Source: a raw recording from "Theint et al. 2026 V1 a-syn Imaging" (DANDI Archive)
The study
Lewy body dementias involve alpha-synuclein aggregates in cortical neurons. Thy1-jRGECO1a mice were injected in primary visual cortex (V1) with alpha-synuclein pre-formed fibrils, which seed aggregates, or a control solution, then imaged awake through a cranial window over the following months.

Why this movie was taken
It is one of many recordings made to measure spontaneous and visually evoked activity, and was not chosen for what it shows. Upper layers of V1, awake head-fixed mouse, 1 month after injection; the file does not say which injection. Two-photon imaging of jRGECO1a, a red calcium indicator that brightens when neurons and their processes fire; it does not report aggregates. Left: fluorescence. Right: dF/F of the same field against each pixel's 30th percentile in this clip, black 0% to white +118%, smoothed; faint flickering grain is photon noise. By protocol, gratings in one of 8 directions were shown to the opposite eye for 1 s, with 3 s gray between; onsets and directions are not in the file. 150 frames, 0 to 59.6 s, each averaging 4 raw frames (10 Hz), so 0.4 s apart; an excerpt. Pixels 1.1 µm. Frames rigidly aligned; motion in depth remains.

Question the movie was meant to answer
Which cells and processes change brightness during grating viewing, when, and how strongly or together?

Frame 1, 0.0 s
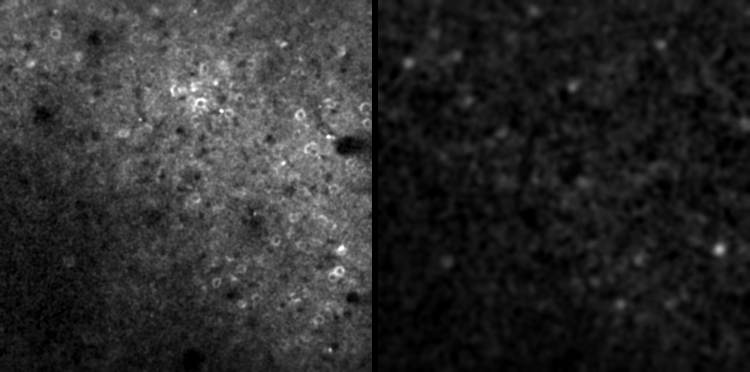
Excitatory neurons in the upper layers of visual cortex fill this field, mostly pyramidal cells if the Thy1 promoter behaves as usual. Many somata appear as rings because jRGECO1a in these mice carries a nuclear export signal (PMC6181368), while the haze between them is neuropil, the unresolved mesh of dendrites and axons. The larger dark gaps are probably blood vessels, and many small ones are likely unlabelled cells or nuclei.

When a neuron spikes, calcium enters through voltage-gated channels and binds the indicator, which brightens quickly. In Thy1-jRGECO1a lines the signal then halves within about 0.2 s after a visual response (PMC6181368), so a cell that stays bright for several 0.4 s frames is probably still spiking. In mouse V1, neurons often prefer particular grating directions, with neighbours differing, so each stimulus should recruit a scattered subset. The recording can test who fires, how strongly and how synchronously, but it shows neither aggregates nor which injection this mouse received.

At this moment the network is mostly quiet. One neuron in the close-up stands well above its own baseline, matching a bright, compact soma in the fluorescence image, and a few scattered cells are weakly raised. The neuropil is slightly and fairly evenly raised, about 9% above its baseline, so broad activity is modest rather than absent. Many bright rings show little dF/F, so their resting brightness probably reflects indicator level or steady calcium rather than current firing.

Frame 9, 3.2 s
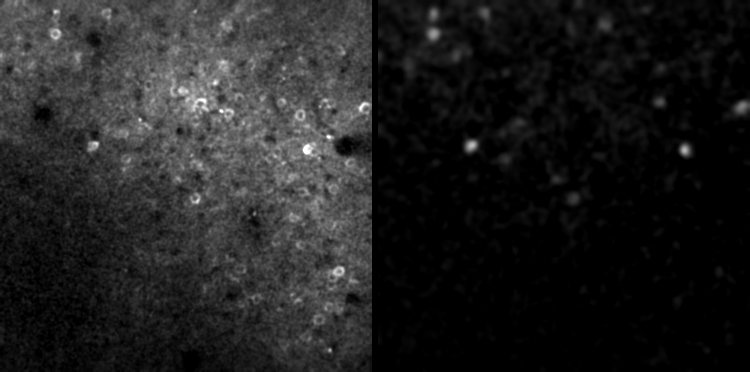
Activity passes between small, shifting sets of neurons rather than sweeping the whole population. The neuron already active at the start brightens further by 0.4 s, is still raised at 0.8 s and is back near baseline by 1.2 s, consistent with a brief burst followed by calcium clearance. At 0.8 s several neighbours near it, plus a few distant cells, rise together within one frame. They stay raised for about a second, some weakening by 1.6 s, and are quiet by 2.0 s. Shared input, visual or spontaneous, could explain that grouping, and its length matches a 1 s grating, but one event cannot establish visual drive.

Three other neurons stand out at 2.0 s. Two fade, while the third stays bright through 3.2 s, suggesting repeated spiking rather than one short burst. A neuron beside the large presumed vessel joins by 2.8 s and remains active, as does one at the field's edge.

Neuropil signal drops across the lower field at 3.2 s while cell rings there stay sharp, so activity in the local mesh of processes has probably fallen; a change of focus is a poor explanation.

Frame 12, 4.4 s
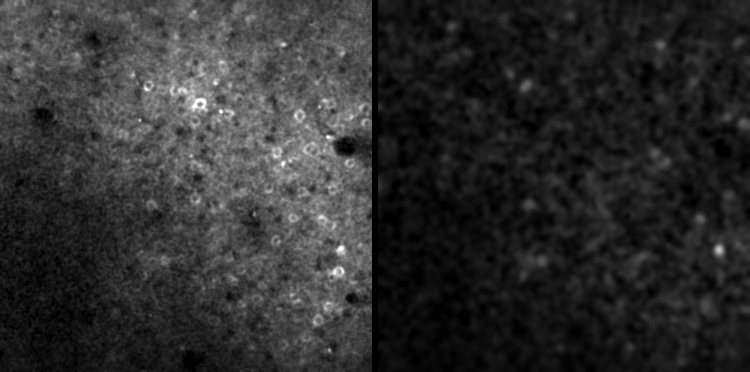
The neurons active at 3.2 s fall quiet, and the compact neuron that was firing at the start of the recording fires again. The neuron with the prolonged response loses most of its signal by 3.6 s, while the one beside the large presumed vessel fades more slowly, reaching near baseline by 4.0 s. Its spiking probably ended later, since indicator decay alone should be similar in both cells. Few cells stand out at 4.0 s. By 4.4 s the compact soma in the lower part of the field brightens sharply within one frame, 4.0 s after its previous peak and consistent with another short burst of spikes. A bright ring close to it shows little dF/F, so the burst is not shared by this near neighbour.

The neuropil recovers from its 3.2 s dip by 3.6 s and is raised by 4.4 s, along with a few weak somata. Shared synaptic and axonal activity building up would explain this, and could herald a visual response, though no stimulus is marked.

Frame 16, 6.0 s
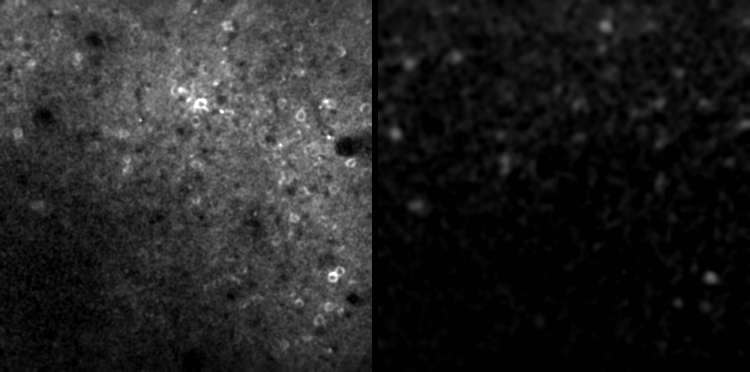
A scattered group of neurons fires nearly together, in a broader shared rise than the one at 0.8 s. By 4.8 s, as the cell that burst at 4.4 s fades, at least ten others have brightened within one frame and the neuropil rises with them. The strongest abuts a bright ring that rises little, and a thin process running from it is probably a proximal dendrite filled with calcium. Another sits beside the large presumed vessel. Most stay raised through 5.2 s, one more joins, and the majority are fading by 5.6 s, when a different cell rises briefly. The strongest cell holds its signal through 5.6 s, implying continued spiking.

Common input reaching only some cells fits this pattern. The onset comes 4.0 s after the first shared rise at 0.8 s, which is the length of one grating cycle, and each response lasts about as long as a 1 s grating. The two groups share few members, as different directions would produce, but two events cannot establish a rhythm.

By 6.0 s the group is mostly quiet. The lower neuropil also darkens while its rings stay sharp, so local activity there has probably fallen.

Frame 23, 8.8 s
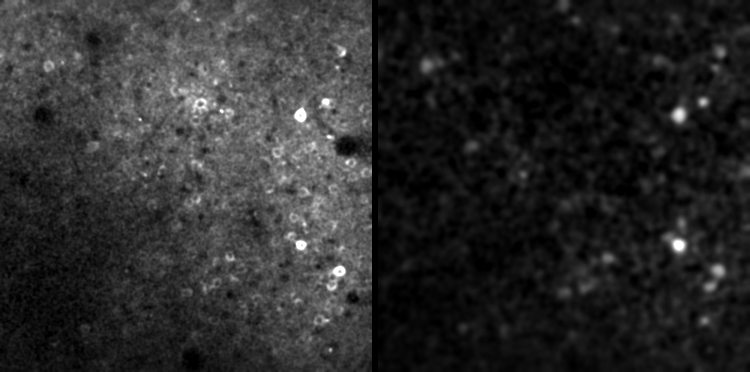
After a lull, a new set of neurons fires nearly together, in a round about as broad as the last. Neuropil signal falls across almost the whole field from 6.4 s and is lowest near 7.6 s. Stable rings stay sharp and keep their brightness above the haze, so network activity in the neuropil has probably fallen. One neuron rises briefly at 6.8 s and is down by 7.2 s, and few stand out through 8.0 s.

By 8.4 s the neuropil lifts and several scattered somata brighten, among them the compact soma that fired at 0.4 and 4.4 s; most fade by 8.8 s as other cells take over. One small soma near the large presumed vessel instead climbs from 8.0 to 8.8 s; it also joined the two earlier rounds. Two neurons jump within one frame at 8.8 s. The upper was already a visible ring, and the lower had also fired in the first round, so calcium influx from bursts is likely in both.

Shared activity has now begun at 0.8, 4.8 and 8.8 s, exactly the 4 s grating cycle. Visual drive is the likely cause, and the changing members fit changing directions.

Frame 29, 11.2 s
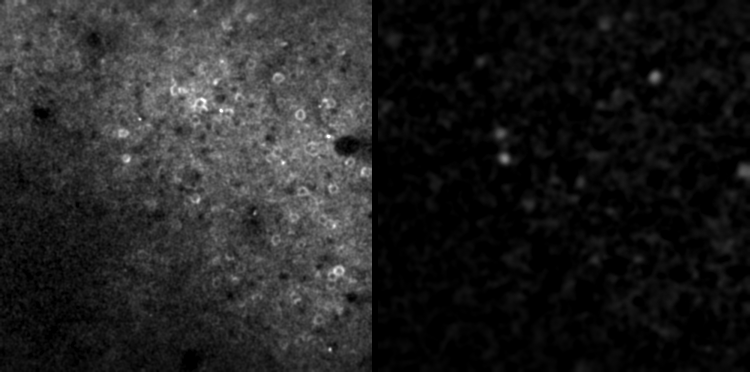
The group recruited at 8.8 s stays active for about another second, then the population quiets. The two strongest neurons decline at different rates: the upper one has lost part of its signal by 9.2 s, while the lower one is still strong then and remains clearly raised at 9.6 s. Because indicator decay is fast, these stepwise declines mean both kept spiking, the lower one longer. The ring beside the small presumed vessel holds its signal from 8.8 to 9.6 s, and more scattered cells join at 9.6 s. The small soma near the large presumed vessel fades slowly until 10.4 s, so its spiking probably continued longer.

At 10.0 s most of the group drops out together, a little over 1 s after it began, as expected when a 1 s grating ends. The ring beside the small vessel rises again at 10.4 s, suggesting a second burst.

By 11.2 s two neighbouring somata, a third distant neuron and one at the field's edge are modestly raised above low neuropil. The two neighbours had led in turn at 10.0 and 10.4 s, so they fire partly independently. This looks like sparse background firing between shared events.

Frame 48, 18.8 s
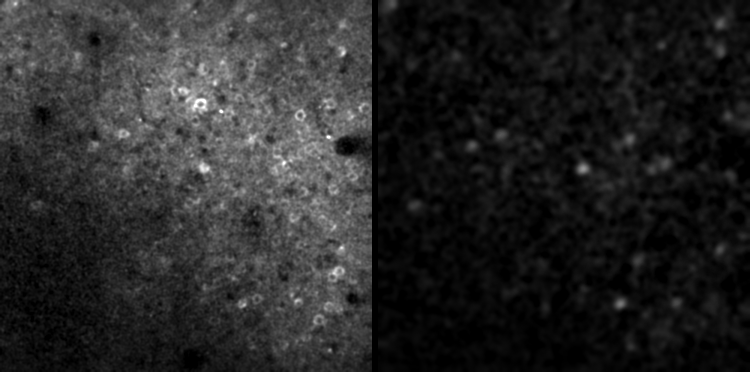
Sparse groups of neurons keep the 4 s rhythm, and touching cells can now be seen firing together. The neurons active at 11.2 s are quiet by 12.4 s, when the compact soma that preceded the earlier rounds is raised with a few others. A weak round follows at 12.8–13.6 s, led by the small soma near the large presumed vessel and a lower one. Neuropil is low at 13.6 s while rings stay sharp, so the lull is probably genuine. The soma near the vessel stays raised until 14.8 s, consistent with repeated spiking.

A ring-shaped neuron near that vessel flares for one frame at 16.4 s. At 16.8 s a stronger round begins: two touching somata beside the small presumed vessel, a neuron near the upper edge and, by 17.2 s, a lower neuron are active, probably spiking until 17.6 s. The pair is near baseline at 18.8 s while the lower cell fades and other cells rise, led by a central soma. Each of the pair earlier fired without the other, one from 4.8 s and one from 8.8 s, so they probably have different but overlapping tuning, though their signals partly overlap.

These rounds begin 4.0 s apart and extend the earlier series, strengthening the case for grating drive.

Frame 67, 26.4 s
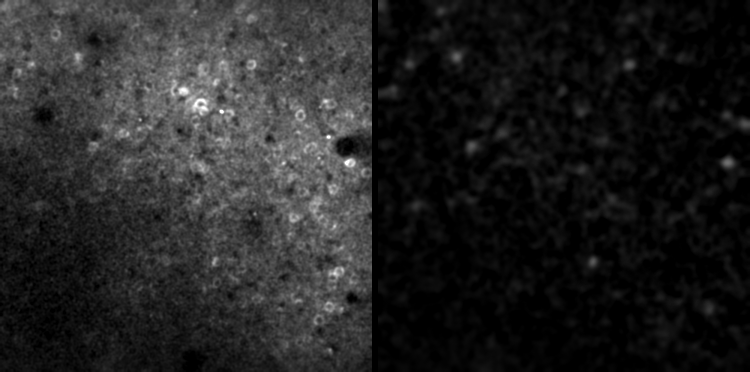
Two strong rounds of firing recruit largely different sets of neurons 4.0 s apart, with quieter periods around them. At 20.0 s the neuropil falls to baseline almost everywhere while rings stay sharp, so shared activity has probably ebbed. From 20.8 s scattered somata rise, and by 21.2 s about ten are raised, led by one near the edge above the large presumed vessel and a neuron whose ring has filled in. Most are near baseline by 22.4 s.

After weak, sparse activity at 24.0 s, one of two adjacent somata beside that vessel is clearly raised at 24.4 s, its neighbour more weakly. Both brighten to the display limit at 24.8 s, along with a few distant cells. They hold their signal until about 25.6 s, so sustained spiking is likely, and the pair may share input. By 26.4 s one retains modest signal, its partner is quiet, and other cells are weakly raised.

Neuropil is low during much of both rounds, so strong somatic firing is selective. Rounds have now begun every 4 s since 0.8 s, making grating drive very likely; changing membership probably reflects changing direction, although the directions themselves are not recorded.

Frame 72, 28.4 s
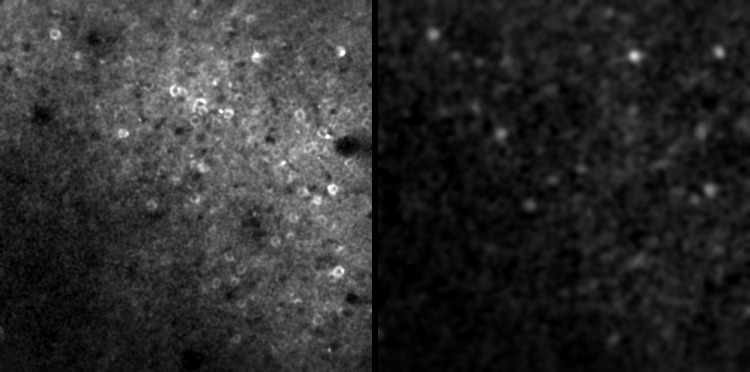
Single neurons burst in the interval between rounds, then a scattered group and the neuropil rise. The remaining activity is weak by 26.8 s. At 27.2 s a soma below the large presumed vessel flares from ring to filled profile. It falls to a moderate signal by 27.6 s and a weak one by 28.0 s, as expected when a short burst ends and calcium is cleared. Its ring is visible before and after, so focus is an unlikely cause. It rises modestly again at 28.4 s, suggesting renewed firing.

A compact neuron at the upper edge above the vessel, one of the leaders at 21.2 s, flares at 28.0 s and remains raised at 28.4 s. By then another has brightened sharply, and several distant cells are moderately raised. The sharp rise was not preceded by visible signal in that cell, so a brief burst is likely but rests on little evidence.

Neuropil also lifts broadly at 28.4 s, which probably reflects shared synaptic drive. By the 4 s rhythm the next round is due only at 28.8 s, so this firing between rounds is probably spontaneous or related to the gray screen.

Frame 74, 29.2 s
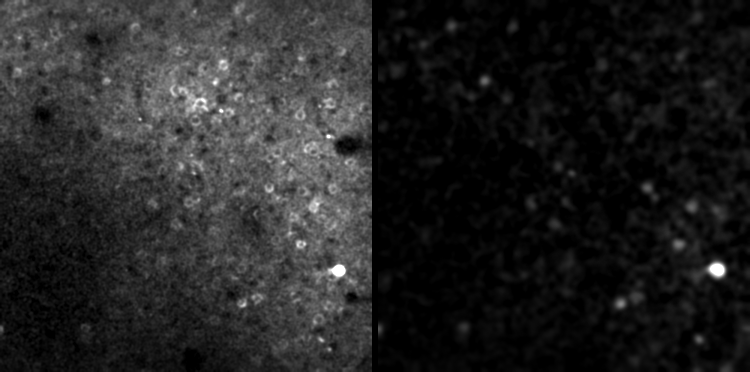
One neuron fires strongly and without pause as the next round begins, while the rest of the group stays weak. The cell, a ring beside the small presumed vessel near the lower edge of the fluorescent region, shows little dF/F at 28.4 s. By 28.8 s it is a filled profile beyond the display limit, and it remains so at 29.2 s. Because its ring was already in focus, a large calcium influx from sustained spiking is the likely cause. A short stub on one side is probably a proximal dendrite. Clipping hides its peak, so it cannot be ranked against the neuron beside the large presumed vessel, which also passed the limit at 24.8 s. A few cells nearby are modestly raised, including some from earlier rounds.

Most of the cells active at 28.4 s drop out within 0.4 s as this different set appears, and neuropil falls by 29.2 s. The exchange comes exactly when a round is due, 4.0 s after the last, so a new grating replacing between-round firing explains it better than movement of the tissue. The round is weak, as it would be if few cells in this field prefer that direction.

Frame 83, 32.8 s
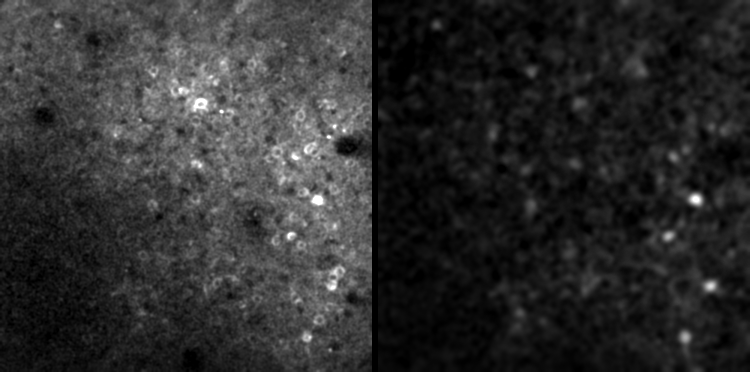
The intensely active neuron ends its burst, another sparse group fires between rounds, and then a familiar ensemble returns. The neuron stays beyond the display limit through 29.6 s and is still strongly raised at 30.0 s. By 30.4 s it is again a ring with weak dF/F, as expected once spiking stops and calcium is cleared. Neuropil falls across the field at 30.4 s while rings stay sharp, so background activity has probably fallen too.

At 31.2 s four neurons far from the large presumed vessel are raised. The uppermost fades first, by 31.6 s, when a soma beside another presumed vessel peaks. A neuron touching the bright ring cluster stays filled through 32.0 s. These different time courses point to separate bursts, and their timing puts them in the gray period.

At 32.8 s four neurons below the large vessel become active, one touching the earlier intense cell, now low. This begins 4.0 s after the 28.8 s round. The same four fired together in the first round at 0.8–1.6 s, 32 s or eight grating cycles earlier. With eight directions in the protocol, the likely explanation is that the same direction has come round again.

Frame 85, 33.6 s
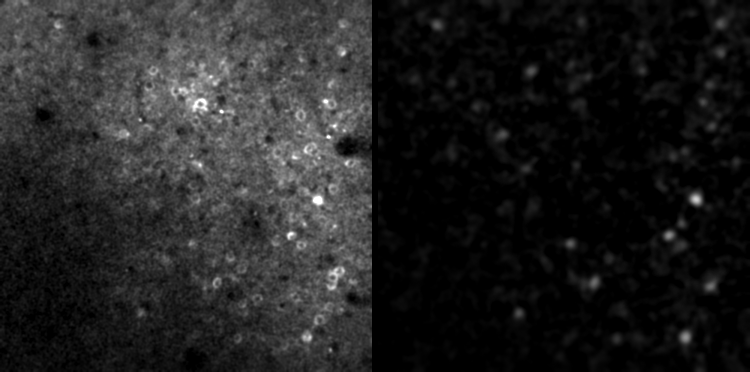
The returning ensemble below the large presumed vessel reaches its peak and starts to fade, with its members following different time courses. The lowest cell brightens further by 33.2 s and the uppermost stays near its peak, so both probably kept spiking, while the cell touching the earlier intense neuron has already lost part of its signal, as expected if its burst ended sooner. The remaining member stays moderately raised throughout, and a soma touching it rises weakly.

A fifth neuron, farther from the vessel, flares at 33.2 s and is weak by 33.6 s. Calcium influx from a short burst would explain this, although its ring was faint beforehand. Several more scattered cells are weakly raised at 33.2 s.

The neuropil is raised at 32.8 and 33.2 s, about 8% above its average brightness, and falls sharply at 33.6 s. Shared synaptic and axonal input therefore accompanies the start of this response and ends before the strongest somata do. The uppermost cell still stands out clearly at 33.6 s, evidence that its calcium remains high. Somatic firing stays selective even though the neuropil responds broadly.

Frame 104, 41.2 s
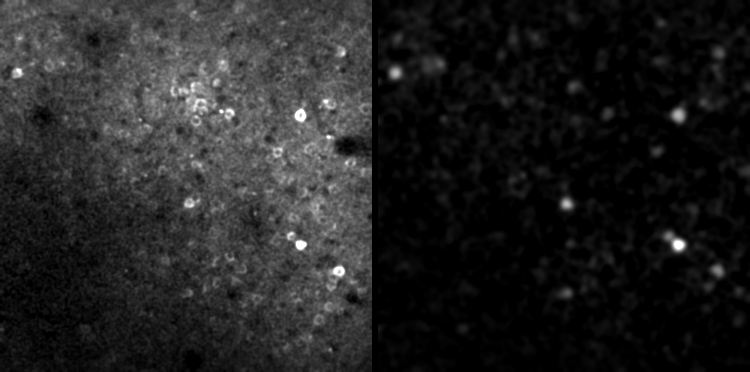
Two further rounds bring back ensembles seen 32 s earlier, and neighbouring cells respond in different rounds. The four-cell group is quiet by 34.8 s, and neuropil falls to one of its lowest levels near 35.2 s while rings stay sharp, a lull that is probably genuine. At 35.6–36.4 s, between rounds, a soma below the large presumed vessel fires; at 36.0 s others near it and a distant cell join briefly.

At 36.8 s a scattered set takes over and lasts until about 37.6 s. Its strongest member, beside the small presumed vessel, and a neuron just below the large vessel both led the round at 4.8 s. At 40.8 s the round of 8.8 s returns: the same upper ring fills in, the same lower soma is strongest, and most are weaker or quiet by 41.6 to 42.0 s. By 41.2 s some members are already fading over low neuropil.

In the three-cell cluster beside the small vessel, adjoining neurons lead from 32.8, 36.8 and 40.8 s in turn, as differently tuned neighbours would. Recurrence of three ensembles after eight cycles is strong evidence that each responds to a particular grating direction, though which one is not recorded.

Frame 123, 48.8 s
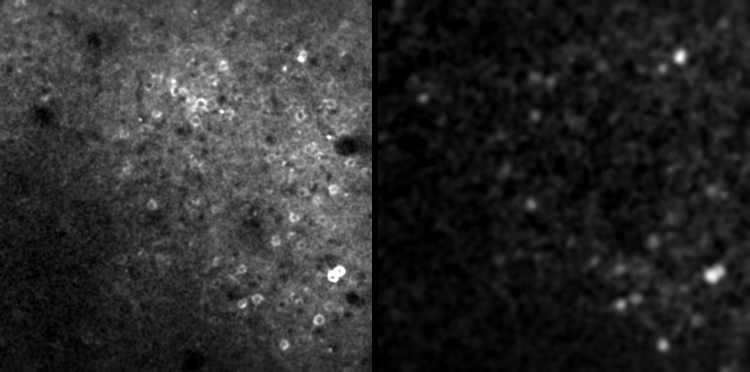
Activity passes through two more rounds on the grating rhythm, and the second strongly recruits a touching pair of neurons. The cells active at 41.2 s have lost nearly all their signal by 42.4 s. From 44.8 s about seven scattered somata are moderately raised, at first over lifted neuropil, and several stay raised until 45.6 s. Some, including a lower soma and the small one near the large presumed vessel, also fired in the weak round at 12.8–13.6 s. Neuropil then sinks to near-silence by 46.4 s with rings still sharp, so the lull is probably genuine.

A soma near the upper presumed vessel and two below the large one fire at 47.6 s, in the gray period, and are quiet by 48.8 s, when a different set takes over. The strongest are two touching somata beside the small presumed vessel. Both rings were visible beforehand, so bursts are likely. They also fired together at 16.8–17.6 s, exactly 32 s earlier, but one led alone at 36.8 s and the other at 40.8 s. Their shared response to one stimulus and separate responses to others point to overlapping but different tuning.

Neuropil also rises before and at 48.8 s, probably reflecting shared input.

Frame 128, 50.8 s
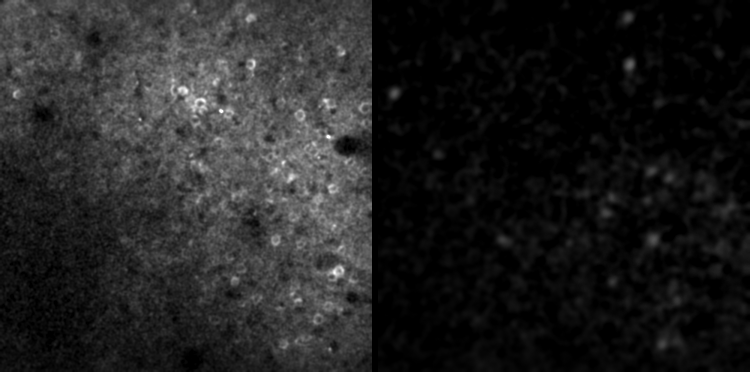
The touching pair beside the small presumed vessel keeps firing together for about another second, then the round ends. Both cells brighten further at 49.2 s, to or beyond the display limit, and stay strong at 49.6 s, so each probably fired repeatedly. The other members follow their own time courses. A lower neuron, which also joined the pair at 17.2–17.6 s, climbs through 49.2 and holds at 49.6 s, the upper neuron begins to fade by 49.6 s, and the lowest is already fading at 49.2 s. Neuropil falls while the pair stays strong, so this firing is selective.

By 50.0 s all of them have dropped steeply. Such a fall within 0.4 s fits spiking that stops when the grating ends, because this indicator halves within about 0.2 s in these mouse lines (PMC6181368). The upper of the pair keeps a modest signal, so it probably stopped last. A soma at the upper edge flares only in that frame; it was not visible beforehand, so a burst is uncertain. By 50.8 s only weak, scattered signals remain.

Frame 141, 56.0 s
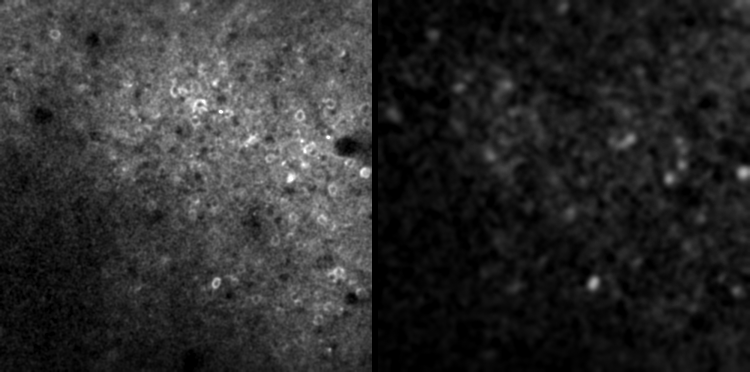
After a lull, the ensemble that fired from 20.8 s returns, and a few other cells fire before the next round. Only weak signals remain at 51.6 and 52.4 s. At 52.8 s scattered somata and the neuropil rise together; by 53.2 s the neuropil has dropped while the somata peak, and they are fading at 53.6 s, so the strongest firing is selective. The leader, above the large presumed vessel, was a visible ring at 50.8 s and is now filled in, as expected from a burst. It also led 32 s earlier, with the same central soma and upper ring beside it, so this is probably the same grating direction again. Most of the group has faded by 54.4 s. Neuropil is very low everywhere at 55.2 s while rings stay sharp, so activity in it has probably fallen.

At 56.0 s, late in the gray period, a soma at the field's edge and one lower in the field stand out as the neuropil lifts broadly. The lower one has flared before, at 33.2 and 42.0 s, without a fixed place in the cycle, so its firing is probably spontaneous. The broad lift may be shared input shortly before the next round.

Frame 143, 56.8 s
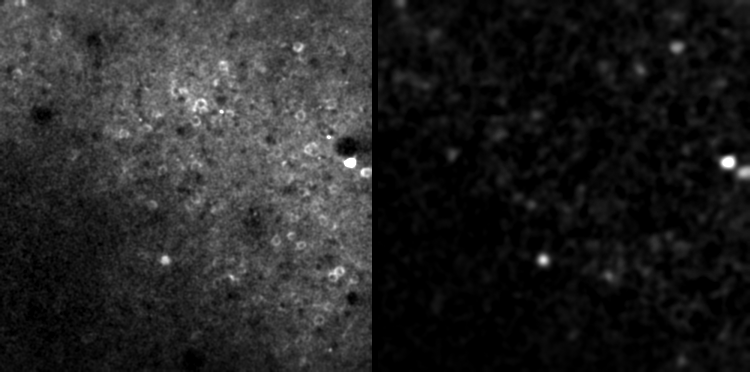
One neuron just below the large presumed vessel fires intensely while its neighbour at the field's edge stays active. The first cell is a moderately raised ring at 56.4 s, then a filled profile beyond the display limit at 56.8 s. Because the ring was already visible and the signal climbs while neuropil falls, a burst with continued spiking is likely. The edge neuron was raised earlier and keeps its signal throughout, so the neighbours overlap but start at different times. The same two neurons fired together at 24.8–25.6 s, 32 s or eight grating cycles earlier, so they probably prefer the same direction and may share input.

Elsewhere the active set turns over as the next round begins. The lower ring active at 56.0 s is quiet by 56.4 s, when two moderately raised somata replace it, then drop out. By 56.8 s a compact lower soma flares where none was clear just before. It too fired with the pair at 24.8–25.6 s, so this is a repeated response rather than a cell drifting into focus. The round starts 4.0 s after the one at 52.8 s, on schedule.

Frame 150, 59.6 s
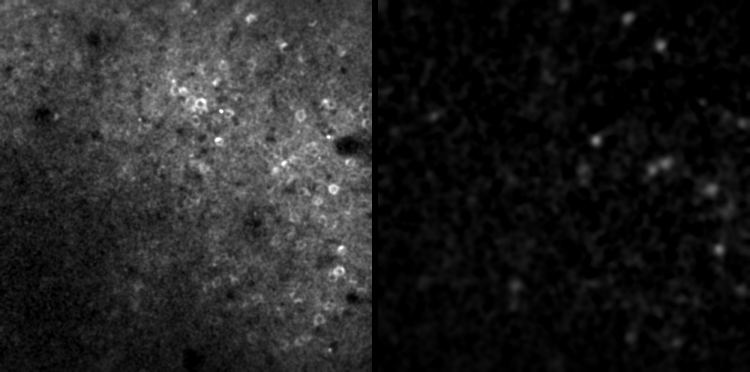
The pair of neighbouring neurons beside the large presumed vessel sustains its firing for about another second, while other cells join only briefly. Both members are strong at 57.2 s, and the one just below the vessel stays beyond the display limit through 57.6 s and high at 58.0 s, implying continued spiking. A soma above the vessel and one in the upper ring cluster flare at 57.2 s and are weak by 57.6 s. Both rings were visible beforehand, so short bursts are likely. The compact lower soma fades stepwise through 57.6 s, as it would if its spiking tailed off. A neuron at the opposite edge peaks only at 58.0 s, after the round, so its firing follows a different schedule.

By 58.4 s the neuron below the vessel is a weakly raised ring and its neighbour is low. Neuropil is at its lowest level while rings remain sharp, so the network is probably quiet. At 59.6 s about six scattered somata are modestly raised, among them the compact soma active at the start and one that fires often between rounds.

This response, from 56.8 to 57.6 s, is the fifteenth on the 4 s cycle, and the seventh to repeat a pattern from 32 s before. The 59.6 s activity falls in the gray period.

